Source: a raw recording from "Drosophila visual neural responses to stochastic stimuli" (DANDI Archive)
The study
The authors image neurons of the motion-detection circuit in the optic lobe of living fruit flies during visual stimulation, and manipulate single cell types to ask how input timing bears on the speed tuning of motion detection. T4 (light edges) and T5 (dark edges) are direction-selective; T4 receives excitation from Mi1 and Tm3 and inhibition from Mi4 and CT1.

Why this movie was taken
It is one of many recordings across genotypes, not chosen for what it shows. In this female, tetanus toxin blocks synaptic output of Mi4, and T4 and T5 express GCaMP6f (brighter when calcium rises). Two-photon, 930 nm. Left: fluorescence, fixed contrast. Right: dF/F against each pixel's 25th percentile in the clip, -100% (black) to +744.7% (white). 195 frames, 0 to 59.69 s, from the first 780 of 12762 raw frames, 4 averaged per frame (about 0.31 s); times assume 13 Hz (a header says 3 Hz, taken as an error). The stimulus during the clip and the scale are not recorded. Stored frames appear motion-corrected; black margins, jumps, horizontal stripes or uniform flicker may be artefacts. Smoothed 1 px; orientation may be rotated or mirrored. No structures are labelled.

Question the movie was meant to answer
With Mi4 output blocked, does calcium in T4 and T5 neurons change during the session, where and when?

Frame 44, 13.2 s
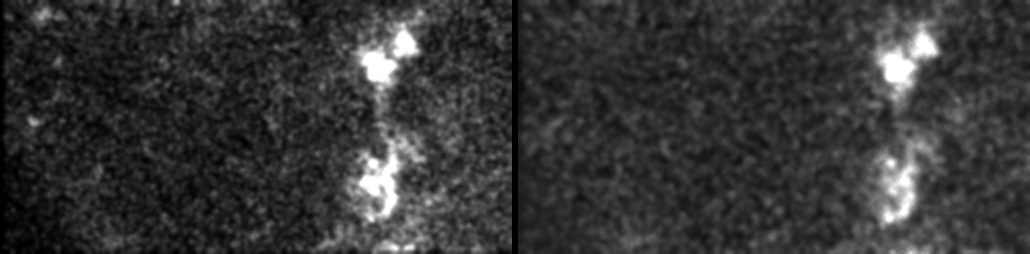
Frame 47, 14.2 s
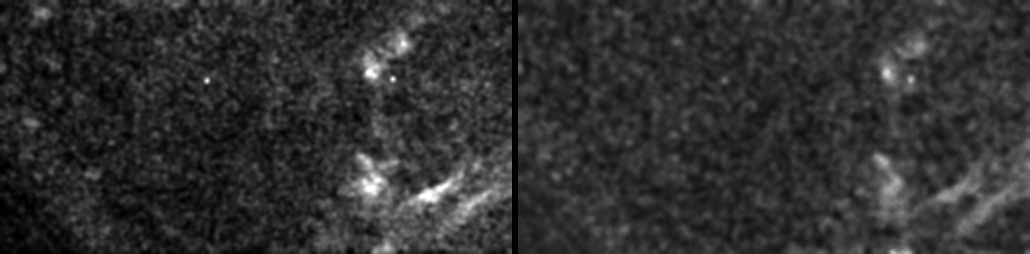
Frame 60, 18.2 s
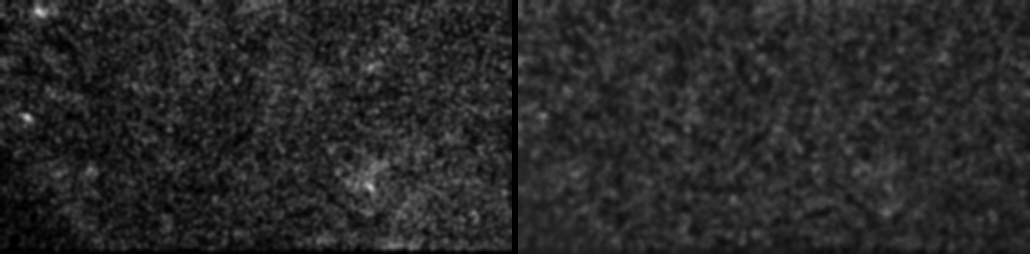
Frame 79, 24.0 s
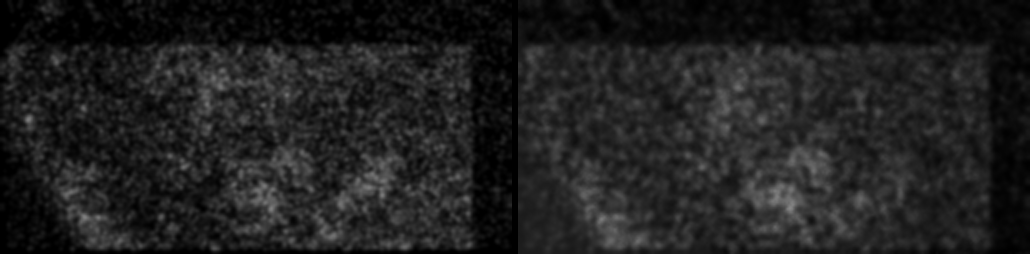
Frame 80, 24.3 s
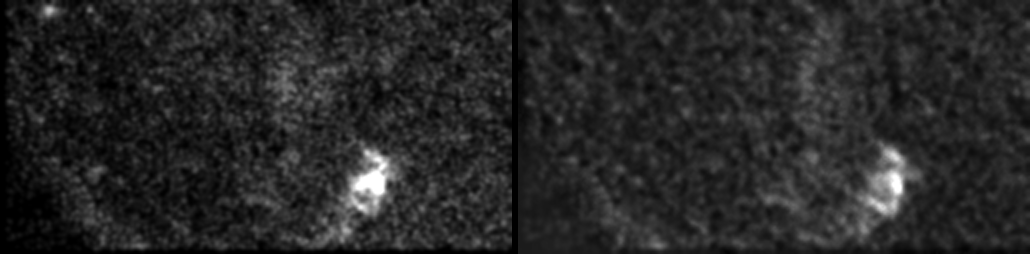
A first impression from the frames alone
The same two swellings respond near-maximally to both travel directions, while the neighbouring clump rows are direction-specific. Frames: the swellings reach or approach the top of the dF/F scale in the first wave and again in the reversed wave, in the same place with the linking process visible. The clump beside them is much weaker in the reversed wave. They barely respond in the second wave, when background light falls. T4 terminals normally favour one direction, so a strong response both ways is unexpected if both waves are opposite bright edges. Inference: the swellings may belong to a cell tuned to an orthogonal direction, to two overlapping cells, or to a T4 that lost null-direction suppression when Mi4 was silenced. The last would be a direct toxin effect, but nothing here singles it out. Clipping at the scale top could hide a real amplitude difference.

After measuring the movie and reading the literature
One nerve ending answers motion both ways
In one fly, a pair of motion-detector nerve endings lit up almost equally for two opposite sweeps, possibly because they prefer up-down motion, and a fly with working Mi4 cells shows similar endings, so blocking Mi4 is not needed to explain it.

What would settle this could not be tested: no stimulus log, no identified vertical motion and no repeat presentations are in the clip. The cause is therefore open.

The observation itself holds, for two swellings at one site in one fly. They brighten about five-fold at 13.2 s and again at 33.8 s, from about 85 to 440-454 and then 410-416 raw units, and stay near baseline around 24 and 46 s. Their pattern matches between waves (0.88 without shift); the linking process matches less well (0.63). Parts are clipped, so peaks are lower bounds; pixels unclipped in both waves give ratios of about 1.0-1.3. The waves run in opposite order, left to right and then right to left, and nearby rows each prefer one wave. Other flies share the timing, so the stimulus schedule sets it.

The favoured reading, about 55%, is that the swellings are terminals of vertically tuned T4 cells. Lobula plate layers 1 and 2 carry the two horizontal directions and layers 3 and 4 up and down (established knowledge). The swellings lie beyond two opposed rows and are reached by a process crossing them, as an axon to layer 3 or 4 should be. A vertical cell has no reason to favour either horizontal direction. Layer, edge polarity and off-axis drive are inferred.

The counts support this only moderately. Over five flies 11 of 40 deep sites and 8 of 86 row sites are roughly balanced, but most deep sites still favour one wave. CT1-CacRNAi has 0 of 3 balanced deep sites and the Mi1 control 1 of 7. Shape-matched balanced sites occur convincingly in 1 of 4 other scored movies, Tm3-SloRNAi, and at the smallest smoothing its deep and row fractions are close (6 of 21, 9 of 28).

Blocking Mi4 is not needed to explain the swellings, because Tm3-SloRNAi has them with Mi4 intact, although Tm3 itself is altered there. Direction-specific rows are not less selective with Mi4 blocked: 3 of 37 balanced against 5 of 49. Against my reading, balanced deep sites are nominally commoner with Mi4 blocked, 4 of 9 against 7 of 31; five flies cannot decide. Two overlapping cells, about 20%, also remain possible.

Four-frame averaging could not create responses in both waves, but depth blur could merge cells, and one trial per direction could give near equality by chance. The nearest opened paper, PMC5582866, reports the layer map and average selectivity of about 0.8; what is left is a single example of a near-balanced terminal. PMC13211874 reports larger null-direction T4 responses after blocking C2 or C3. The source paper could not be opened. The finding is real but probably ordinary.

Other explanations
1) Two or more cells sharing the site, about 20%. For: terminals overlap densely, A and B are separate lobes, and two-photon depth can merge cells. Against: same shape and centroid in both waves, A/B r = 0.98. 2) Lost null-direction suppression in a T4 because Mi4 is silenced, about 10%. For: Mi4 is a null-side input; balanced deep sites are nominally commoner in Mi4-TNT flies (4 of 9) than in Mi4-intact ones (7 of 31), which goes against my reading but is too few to decide. Against: direction-specific rows are not less selective with Mi4 blocked (3 of 37 balanced against 5 of 49), and balanced sites exist with Mi4 intact in Tm3-SloRNAi. That fly carries its own manipulation of Tm3, so it is not a clean control. 3) A labelled cell that is not T4/T5, about 7%: isolated and sparse, but the position and process fit T4/T5. 4) Clipping or registration hiding a large difference, about 5%: unclipped ratios 1.0-1.3 and no black margin at the swellings at the peaks speak against it. Remainder: unlisted.

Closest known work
Nearest for the favoured reading: PMC5582866 (opened, passages): T4/T5 in four layers prefer four cardinal directions, direction selectivity about 0.8 on average in every layer for gratings and similar for ON and OFF edges. Same: layer logic. Differs: population averages in flies without Mi4 block. Left as new: only one single-trial example of a near-balanced terminal. PMC8769539 (opened, passages): layers A/B with two subtypes each, C up, D down; wild-type population. PMC13211874 (opened, passages): blocking C2 or C3 raises T4 null-direction responses; nearest for the toxin reading, other cell types. PMC7069908 (opened, passages): review, Mi4 with CT1 and C3 on the T4 null side. PMC5047565 (opened, passages): diagonal motion activates regions overlapping those of two cardinal directions.

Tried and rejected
First automatic site search gave zeros in two movies because border pixels became missing values; discarded, repeated with a corrected mask and with three smoothing widths and two thresholds. At the higher threshold the Mi1 control has no deep sites at all, so it is uninformative there. Whole-field percentages are contaminated by stimulus light and the bright rim and not used. The zero-time signal was not counted as a response. Layer boxes were drawn after seeing the maps, a possible bias. My first version called balanced deep sites repeated in 2 of 4 movies; narrowed to 1 of 4 because the 83435 site peaks late. Data form: a single plane, not a projection, but with depth blur that may merge cells; averaging four raw frames (0.31 s) blurs timing and peak height and cannot create responses in both waves; excerpting 780 of 12762 raw frames leaves one trial per direction and may omit vertical epochs, so chance trial-to-trial variation could produce the near equality. Display clipping compresses the difference.

